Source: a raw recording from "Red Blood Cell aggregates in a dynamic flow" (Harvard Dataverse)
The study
The authors developed an automatic method to detect red blood cell aggregates and label them by size in microfluidic flow. The collection covers two blood samples (#6 at 23 °C, #11 at 37 °C, so sample and temperature are confounded), three hematocrits (5, 10, 15%) and five flow rates, one recording each.

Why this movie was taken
It is one condition of that grid: sample #11, human red cells in their own plasma at 5% hematocrit, 37 °C, nominal flow 5 µL/hr, listed shear rate 10.7/s (listed shear rates do not always follow nominal flow across the set). It is one of five plain greyscale recordings without the detection overlay. Transmitted light, 20X, no stain. The two dark horizontal bands are the channel walls; between them, entraining fluid is above and blood below. Motionless specks are probably dirt. 60 frames, 0.125 s apart as listed (acquired at 160 frames/s, subsampled to 8/s), 0 to 7.4 s; about 0.54 µm/pixel, cropped and downsized 2x. Time since flow onset is unknown; no stimulus is recorded. Single view, so depth is not resolved.

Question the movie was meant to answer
How are the red cells grouped under this flow condition, what sizes are any groups, and do they change while in view?

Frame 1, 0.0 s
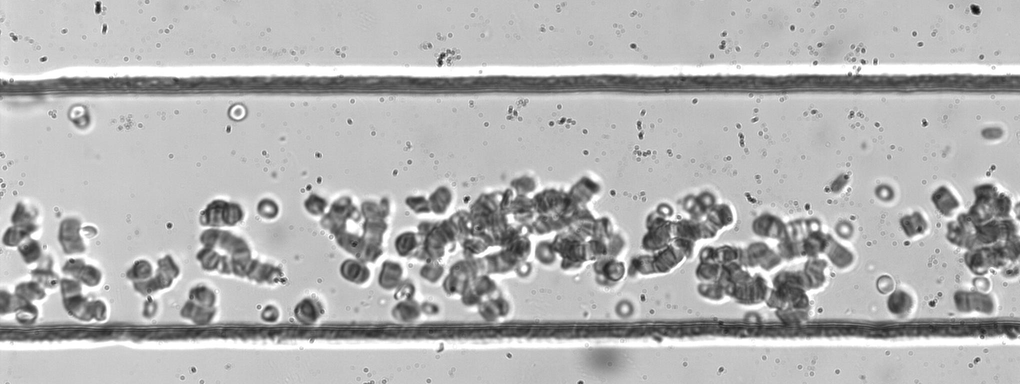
Human red blood cells are flowing here in their own plasma, driven by the fluid layer streaming above them. Each cell is a flexible, nucleus-free biconcave disc packed with haemoglobin, and its refraction and absorption supply the contrast. Known from other work: at low shear, plasma proteins, chiefly fibrinogen, draw the discs face to face into rouleaux, either by bridging membranes or by being depleted from the gap between them. The sialic-acid charge on the membranes opposes this weak, reversible adhesion, and flow can pull stacks apart or bring cells into collision. The recording asks where that balance settles at a listed 10.7/s, 5% hematocrit and 37 °C.

At this moment adhesion is clearly prevailing in much of the blood layer, despite the low hematocrit. The discs stack like coins, their edges forming cross-bands, and one rouleau bends into a hook, so the stacks are flexible. Elsewhere stacks join side to end into branched clusters, the largest apparently spanning roughly 120 µm, although overlap in depth could merge separate groups. Short stacks and single ring-like discs persist between them, so sizes are broad. A few cells lie in the entraining fluid, nearly alone. At the listed scale, sharp edge-on discs measure 10–12 µm across instead of the usual 8, so lengths and speeds given here may be about a quarter too large. One frame cannot show whether groups are growing or breaking.

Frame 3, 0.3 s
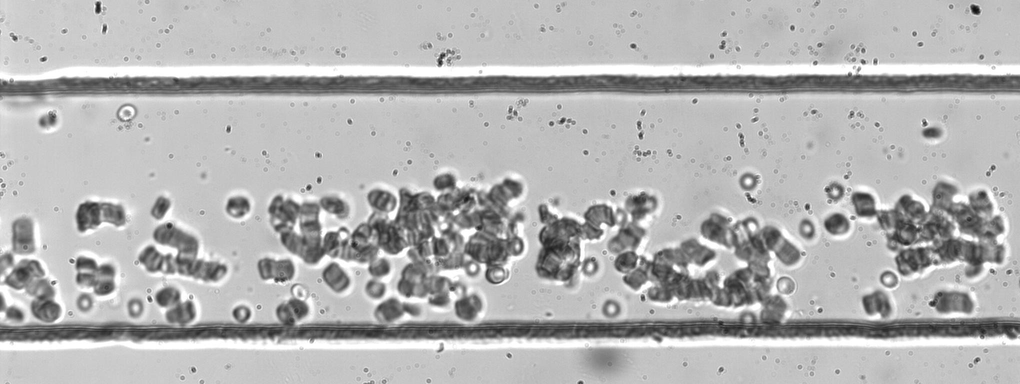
Shear across the blood layer is now carrying, stretching and folding the aggregates faster than it disperses them. Flow runs from the branched clusters toward the hooked rouleau. Cells at the top of the blood layer advance about 40 µm, while one ring-like disc near the blood-side wall moves only about 6 µm, although its unknown depth may also slow it.

The hooked rouleau tumbles and folds into a compact clump within a quarter second. Its membrane contacts probably slide and bend without releasing, though some of the compaction could be end-on viewing. Its trailing arm thins into loosely spaced discs, possibly beginning to detach. The branched cluster behind it lengthens because its wall-side cells lag, yet its open loop persists. Ahead, the largest cluster catches a slower U-shaped stack and now touches it in projection, so this may be either growth or overlap in depth. Smaller V-shaped stacks travel almost unchanged.

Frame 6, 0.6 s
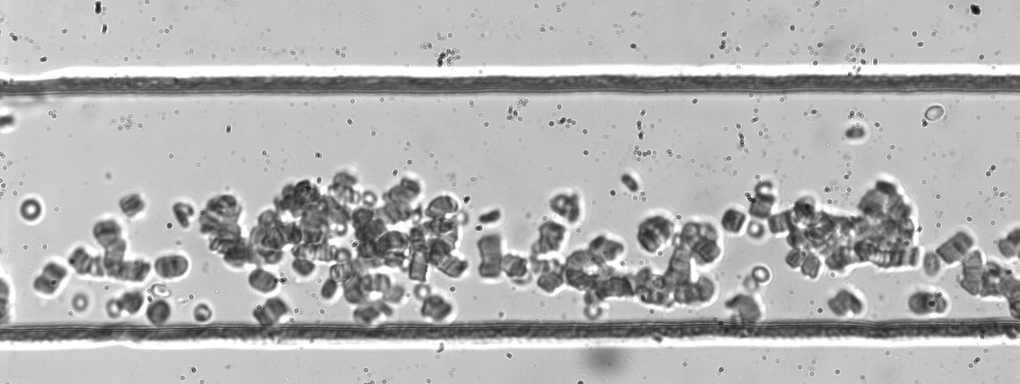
Shear is reshuffling the aggregates, probably both passing cells between groups and bringing groups together. The clump formed by the hooked rouleau opens again: its leading cells run onto the rear of the largest cluster, while an upright stack, apparently from the clump, lags and ends up against the branched cluster behind. This fits weak membrane contacts that slide, yield in one place and may re-form in another, but projection cannot prove that either contact is adhesive.

The U-shaped stack folds shut, yet stays alongside the largest cluster as both advance. That persistence makes attachment more likely than chance overlap. Meanwhile gaps open inside the largest cluster, so it is loosening even as it gains neighbours.

The velocity gradient probably drives this: a single disc above the blood layer advances about 60 µm, one near the blood-side wall only about 10 µm. The upper disc also turns from face-on to tilted, as expected of a cell rotating in shear.

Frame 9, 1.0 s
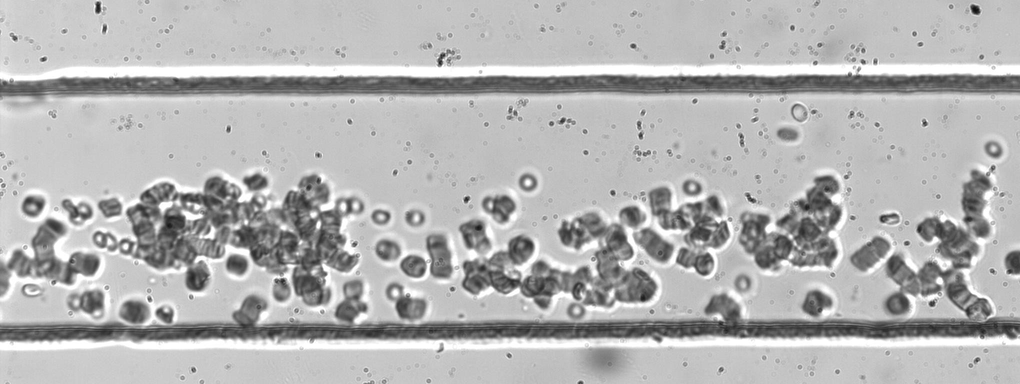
Flow is now breaking some aggregates while others hold, so grouping looks like continual exchange rather than simple growth. The clearest break is in the dense cluster upstream of the branched one: its leading stacks pull forward, its neck thins, and a gap of several micrometres separates two groups by 1.0 s. The leading fragment then comes up against the branched cluster, probably because cells at different heights in the velocity gradient travel at different speeds.

The upright stack that had lain against the branched cluster now stands clear, so that contact was either a brief adhesion or an overlap in depth. It still travels as one piece, which suggests that broad face-to-face bonds within a rouleau outlast smaller contacts between rouleaux.

The largest cluster stays together and shortens along the flow as its rear catches up, consistent with tumbling or folding. Loose ring-like discs string out ahead of it, possibly shed from the U-shaped stack.

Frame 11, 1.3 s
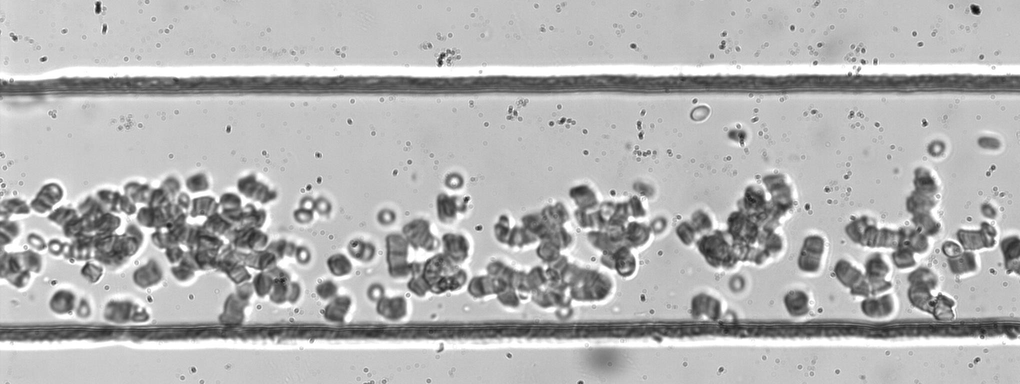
Shear is dividing the largest cluster while cells elsewhere regroup, which supports continual exchange. After shortening, the cluster lengthens again: its leading stacks draw ahead and a cleft opens behind them from the wall side, leaving an apparent bridge along the top, so separation is incomplete. Its lowest stacks lag at the rear. This probably reflects faster flow pulling on the upper cells while weak contacts between rouleaux yield; individual stacks keep their cross-bands.

Farther upstream, the branched cluster's leading stacks separate from its main body and close up with the upright stack and its neighbours into a compact, ring-like group. The upright stack's independence at 1.0 s was therefore brief. Near the blood-side wall, a small cell advances about 13 µm while the larger one ahead moves about 9 µm, and they now touch. Speed differences thus bring cells together as well as pull them apart, though projection cannot show whether these new contacts are adhesive.

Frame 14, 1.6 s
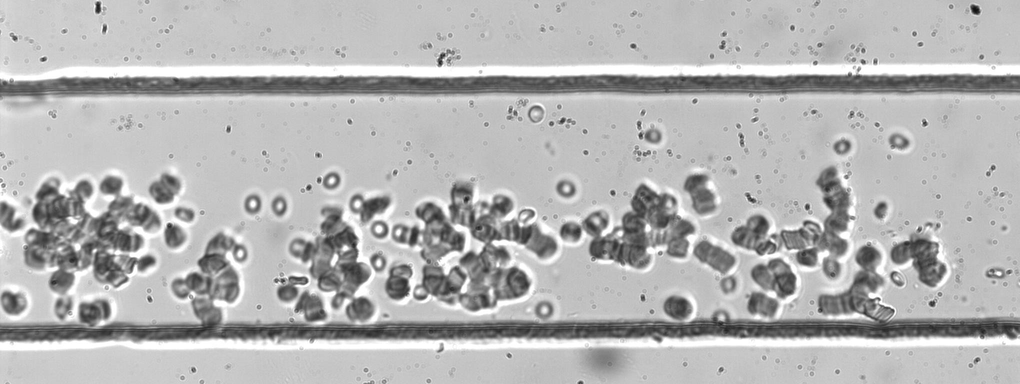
Shear finishes splitting the largest cluster. The bridge thins and parts within a quarter second, so the leading stacks move ahead as a separate group while the remainder rounds into a looser mass with internal gaps. Its lagging lower stacks also drop off and come up against a slow doublet near the blood-side wall, probably because they have entered slower plasma. The branched cluster stays together and shortens. The ring-like group behind the largest cluster loses its opening and becomes a compact, roughly upright clump.

An isolated stack farther upstream turns from upright to oblique, its upper end leading, yet remains whole. This is shear rotation, and it again suggests that face-to-face contacts outlast those between rouleaux.

The flow is also picking up: cells beside the wall and in the entraining fluid both travel about 10–15% faster than in the previous interval. A doublet atop the layer advances about 47 µm and the wall-side one about 15 µm, an average gradient of only 1–2/s across the layer. The gradient is uneven, reaching roughly 4–5/s in the 25 µm beside the wall. Most tracked aggregates therefore feel less in-plane shear than the listed 10.7/s, which could help explain why large ones survive.

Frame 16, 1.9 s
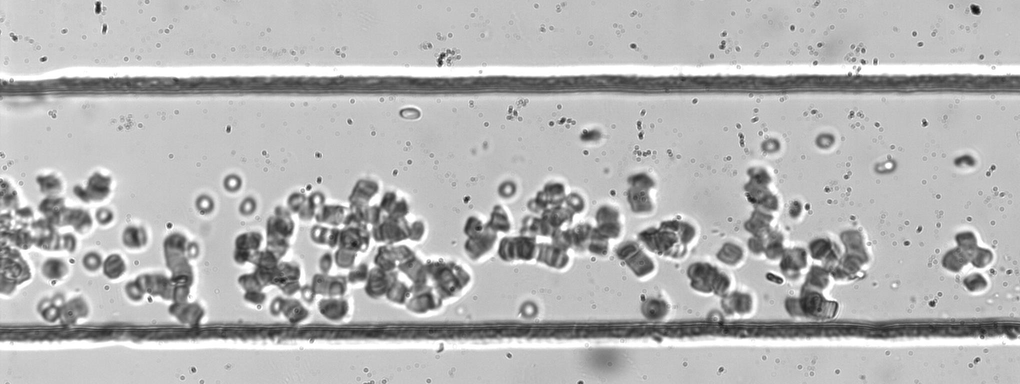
Flow is both building and dismantling aggregates, because neighbouring cells travel at different speeds and the whole stream is accelerating: wall-side and upper cells alike now move about a fifth to a quarter faster than in the previous interval. The branched cluster rotates: its upper stacks advance about 50 µm and its wall-side end about 32 µm. The upper stacks run onto the slower clump ahead, so the two now form one arching group roughly 120 µm long around an open plasma space. Its trailing stack comes free and is approached by the next cluster upstream. Whether these contacts hold is not yet clear.

Depth also matters. Near the bent stack by the blood-side wall, a cell seen edge-on covers about 61 µm while the stack covers about 22 µm, and they now overlap. A short stack that overlapped the bent stack has likewise moved clear ahead. Both were probably passing in a faster plane without adhering. The edge-on cell travels near 250 µm/s only some 20 µm from the wall; if fluid rests there, its plane has a shear of roughly 10/s. That is close to the listed value, which the authors' related work takes at the channel mid-plane [PMC6053157]. Most aggregates are therefore probably in slower planes. The bent stack keeps its side branch, so some joints between rouleaux do hold.

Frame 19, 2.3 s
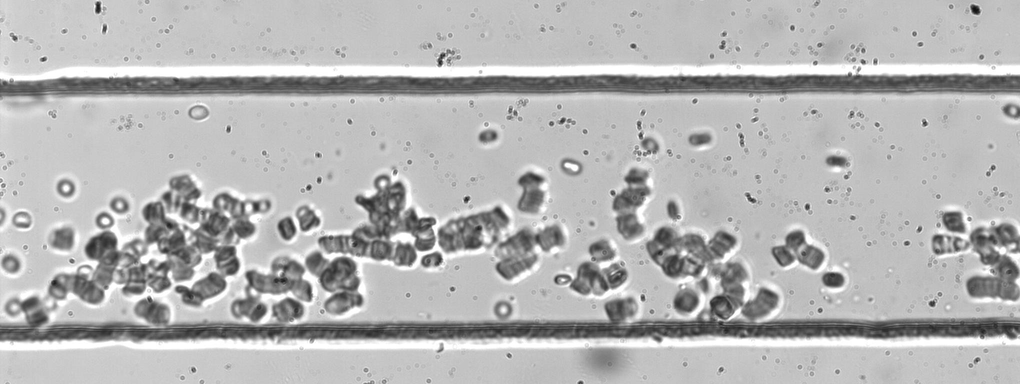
Shear is taking apart the arching group formed at 1.9 s as the stream nears its fastest so far, so at least one of its joints was short-lived. The upper stacks advance about 97 µm, the trailing stacks nearer the wall about 57 µm, and a clump beside the wall only about 25 µm. The upper cells crowd onto the front limb and shrink the enclosed plasma space, while the rear limb stretches and parts, leaving a gap of roughly 10 µm. Individual stacks in both halves keep their cross-bands, again pointing to joints between rouleaux as the weak places. Wall-side cells now move at about 55 µm/s, against about 32 at 1.0 s, so stronger pulling probably contributes to the break.

The leading half also overruns the bent stack, whose wall-side end now lags behind the rest. That corrects my last note: only part of its branching held.

Upstream, a compact clump opens into an oblique rouleau about 35 µm long and comes up behind the next cluster, apparently passing a slower stack on the way, probably at another depth. A three-part group farther upstream stays joined while its neighbouring cell falls behind.

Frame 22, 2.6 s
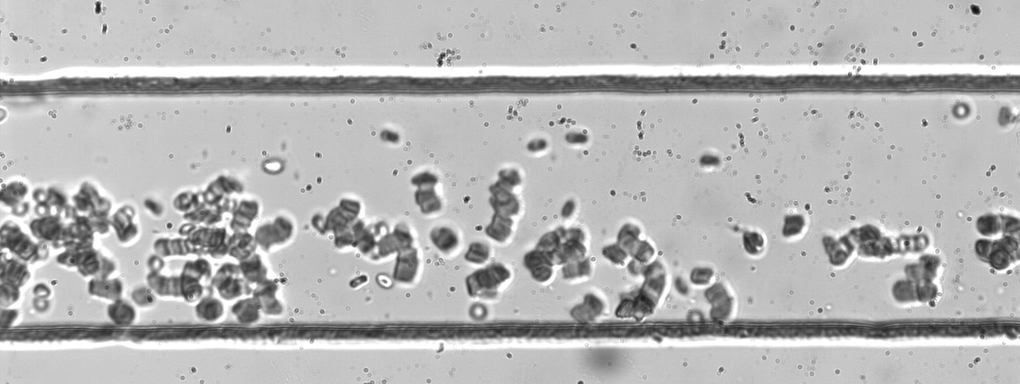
Flow keeps exchanging partners between aggregates, and its speed peaks and begins to fall within this interval. Wall-side cells slow from about 55 to 47 µm/s by the end. The dense cluster upstream of the bent stack pulls clear and advances about 67 µm, while the three-part group behind it advances about 90 µm, stays joined and comes up against the bent stack's upper end. A stack next to the wall moves only about 18 µm.

Farther downstream, a horizontal rouleau and the stacks above it ride over slower wall-side stacks into one compact group, so crowding may be overlap rather than growth. The rear of the leading cluster is drawn into an oblique chain trailing toward the wall, and the plasma space beside it widens.

Depth matters strongly: one bright single cell travels about 160 µm, whereas another nearer the entraining fluid travels about 52 µm. They are probably in different planes. Two upright rouleaux stay whole and nearly upright, consistent with durable face-to-face contacts under locally modest in-plane shear.

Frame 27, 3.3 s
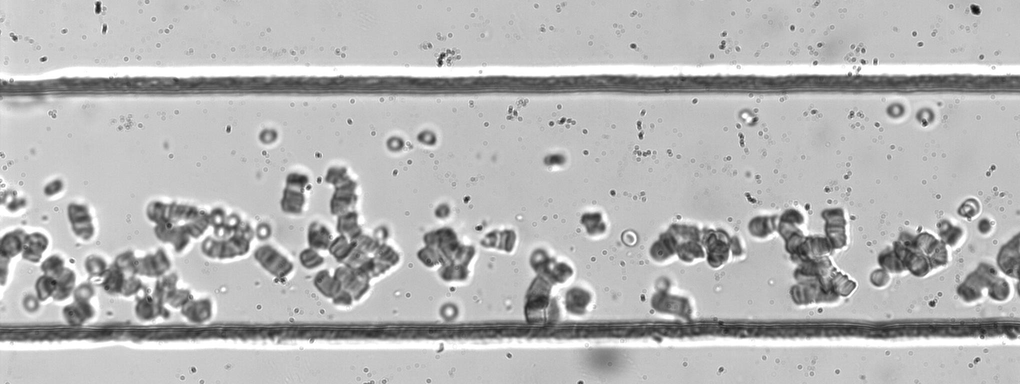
Shear is pulling the leading cluster apart by level, while behind it similar speed differences pile stacks together. The stream as a whole slows by about a third during this interval, so these exchanges do not need the fastest flow. One of the leading cluster's upper stacks advances about 90 µm, but a disc beside the wall only about 22 µm, so the upper part runs ahead and the wall-side stacks straggle behind as a looser group.

Behind it, the dense cluster overtakes slower stacks and meets the foot of the longer upright rouleau. Together they form one group, about 70 µm across the flow, that persists over the last few samples. On the way the dense cluster sheds its rear stacks, and plasma separates them by 2.9 s. The three-part group, having outrun the bent stack, runs into these shed stacks by 3.0 s and folds with them into a compact rosette. Cells have thus passed from one group to another, if the rosette is a true contact.

Farther upstream, a fast cluster runs onto a slower stack nearer the wall and becomes branched, although its upright arm keeps its cross-bands. These collisions look like growth, but overlap in depth remains possible. The bent stack itself swings upright beside the wall, probably rotated by local shear.

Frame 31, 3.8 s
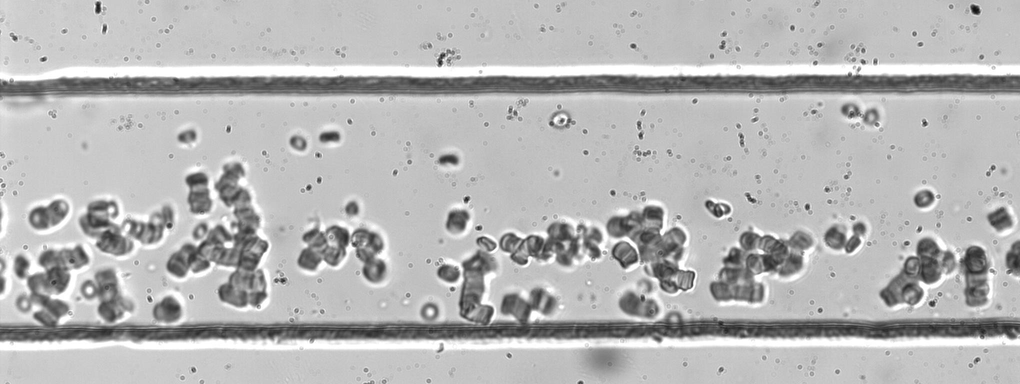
Shear undoes one recent collision while another contact survives. The branched cluster farther upstream loses its wall-side stacks: its upright arm advances about 97 µm, but the stacks below advance only about 42 µm and separate. The next cluster, advancing about 73 µm, comes up against them, while the upper part reaches the chain-like cluster ahead. The growth I suggested there at 3.3 s was therefore brief, either a weak joint or overlap.

By contrast, the group containing the longer upright rouleau still spans about 75 µm across the flow. Its top and foot advance similarly, about 58 and 51 µm, so little pulls them apart; real adhesion is likely but unproven. It also closes on a short stack ahead, which swings through upright to the opposite slant without breaking, probably pushed by the approaching cells.

Farther downstream, a short leading stack detaches from its more slowly moving cluster. The rosette, overrun by a trailing stack, opens into an arch.

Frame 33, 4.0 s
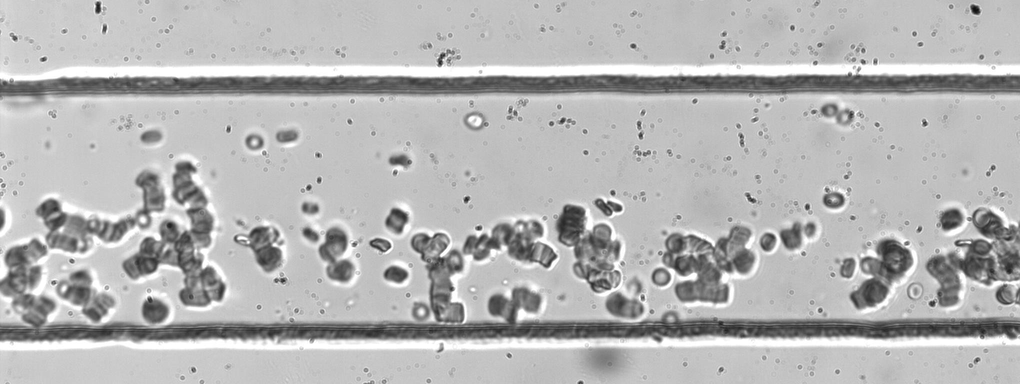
Shear pulls the arch apart while the group containing the longer upright rouleau still holds. The arch's leading limb advances about 32 µm and its trailing limb about 17 µm, so the joint yields within the first eighth of a second and the gap reaches nearly 20 µm. The upright group's top and foot advance almost equally, about 25 and 22 µm, so it keeps its roughly 75 µm span. The short stack ahead keeps pace, so the approach I described has stalled.

Cells also change partners directly. A short stack leaves the cluster with the upright arm, travels about 44 µm and meets the rear of the next cluster ahead. That cluster's leading stacks break away and overrun the slower upright stack beside the wall, making a Y shape. Such exchange can keep large groups present without net growth, although both new contacts could be overlap in depth. The broken and surviving joints again suggest that local speed difference, as well as adhesion, decides which groups last.

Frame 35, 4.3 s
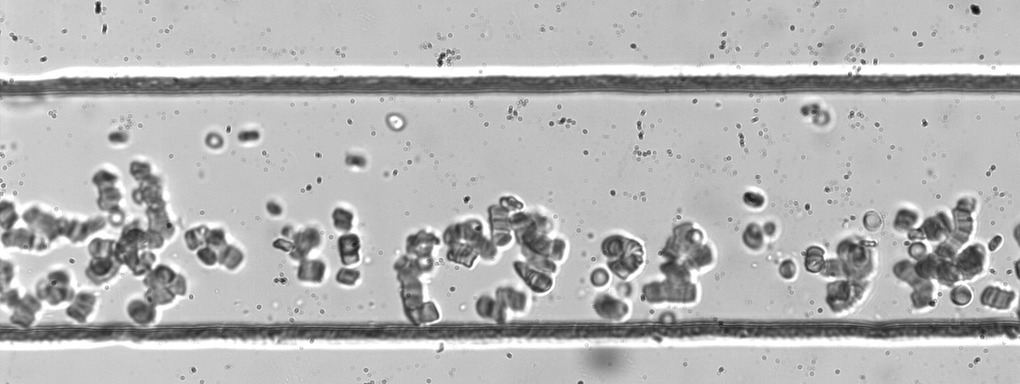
Flow exchanges partners at the Y-shaped contact. Within an eighth of a second the leading arm pulls free of the slow upright stack beside the wall, then travels on, about 43 µm in all, to line up between two cells that advance only 25–29 µm. Meanwhile the stack's wall-side foot moves about 12 µm, and a short stack from the next cluster arrives at its top. The Y was therefore a passing contact, either weak or an overlap in depth. The rest of that cluster is met by faster stacks from behind, and together they arch over roughly 60 µm.

Farther upstream, a cluster splits: its leading clump advances about 30 µm and its base about 16 µm, opening a gap of about 10 µm.

The group with the longer upright rouleau still holds, its top and foot moving about 24 and 20 µm. The joint to its foot has narrowed, though, as the foot closes on a slower wall-side cell, so this may be where it fails next.

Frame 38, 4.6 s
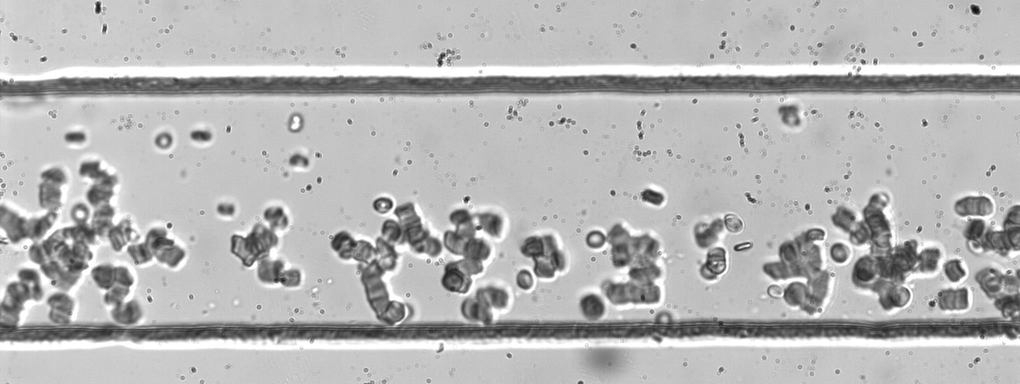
Shear breaks the group containing the longer upright rouleau at the joint that had narrowed, even though the stream is now at its slowest so far, with upper cells at only about 70 µm/s and wall-side cells at about 23. Local speed differences and a weak joint therefore suffice; strong overall flow is not needed. By 4.5 s plasma separates the foot from the dense middle, which advances about 36 µm against the foot's 27 µm. The foot stays against the wall-side cell, which moves only about 8 µm and may be holding it back. The rouleau keeps its cross-bands, and the small branched group behind, moving about 39 µm, meets its lower end. The aggregate thus loses one partner and apparently gains another.

Upstream, the arch over the slow wall-side stacks also divides. Its leading half runs onto the slow upright stack, which tilts as its top moves about 22 µm and its foot about 16 µm, while the rear half rides up over another wall-side stack.

An edge-on cell crosses the dense middle at nearly 200 µm/s and emerges ahead uncaptured. It is probably at another depth, so not every new contact counts as growth.

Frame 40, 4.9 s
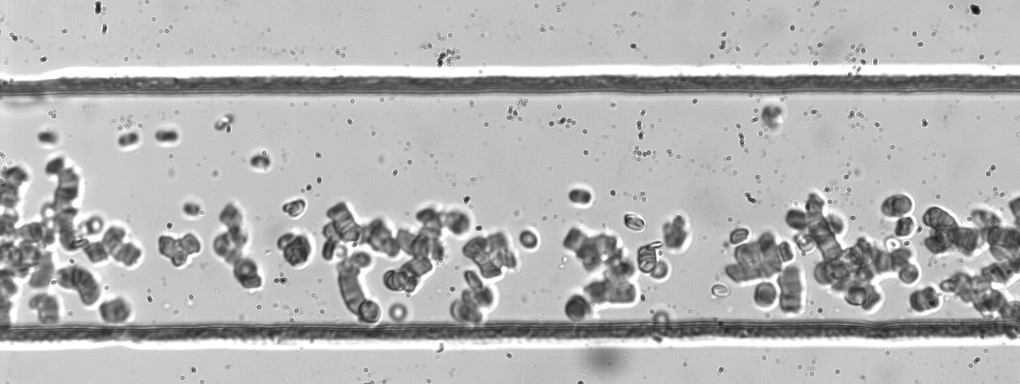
Shear splits the small groups behind the upright rouleau again, while the rouleau itself holds. The first group upstream of the rouleau's branched follower is still linked at 4.8 s. By 4.9 s its leading clump, advancing about 38 µm, has left a plasma gap of nearly 10 µm behind it. The cells it leaves behind advance only 18–24 µm and line up as a steep chain.

Near the wall, the former foot also comes free: it moves about 17 µm, the wall-side cell about 6 µm, and its stacks gather into one curved, cross-banded rouleau. The wall-side cell therefore held it only briefly, if at all.

At the slow upright stack upstream, the leading clump leaves and the next stacks, advancing about 37 µm, replace it overhead, in a chain apparently 75 µm long.

The contact I inferred between the rouleau and its branched follower is doubtful: plasma still shows between them at 4.8 s, and by 4.9 s an edge-on cell moving at about 180 µm/s, probably at another depth, overlies that space.

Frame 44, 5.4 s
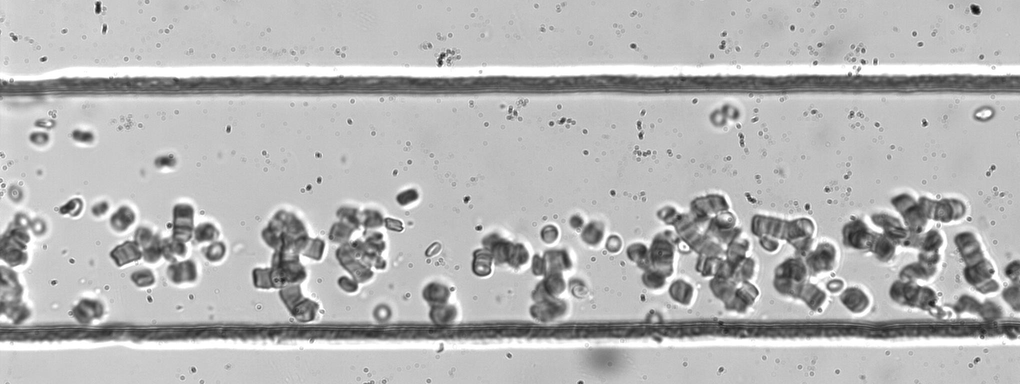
Shear transfers stacks between groups again, now most clearly in the dense upstream blood, as the stream speeds up once more: upper cells rise from about 80 to 100 µm/s and recover part of their earlier speed. A cross-banded rouleau leads a long chain there at 5.1 s. By 5.3 s the chain has parted behind it, and plasma soon separates them by about 15 µm. The rouleau advances about 90 µm overall and comes to lie over slower stacks left behind by the cluster ahead. It stays whole, roughly 35 µm long, so the joint between stacks gave way first, as before. Its new contact may be overlap in depth.

The chain over the slow upright stack also breaks: its first stack travels about 84 µm and joins a loose group ahead. The stacks behind settle above the slow stack, whose foot moves about 33 µm. They briefly arch onto the following cluster, but by 5.4 s a narrow gap divides them.

The longer upright rouleau leaves view still upright, so its contact with its follower stays unresolved. Large and small groups persist together, with no clear net growth.

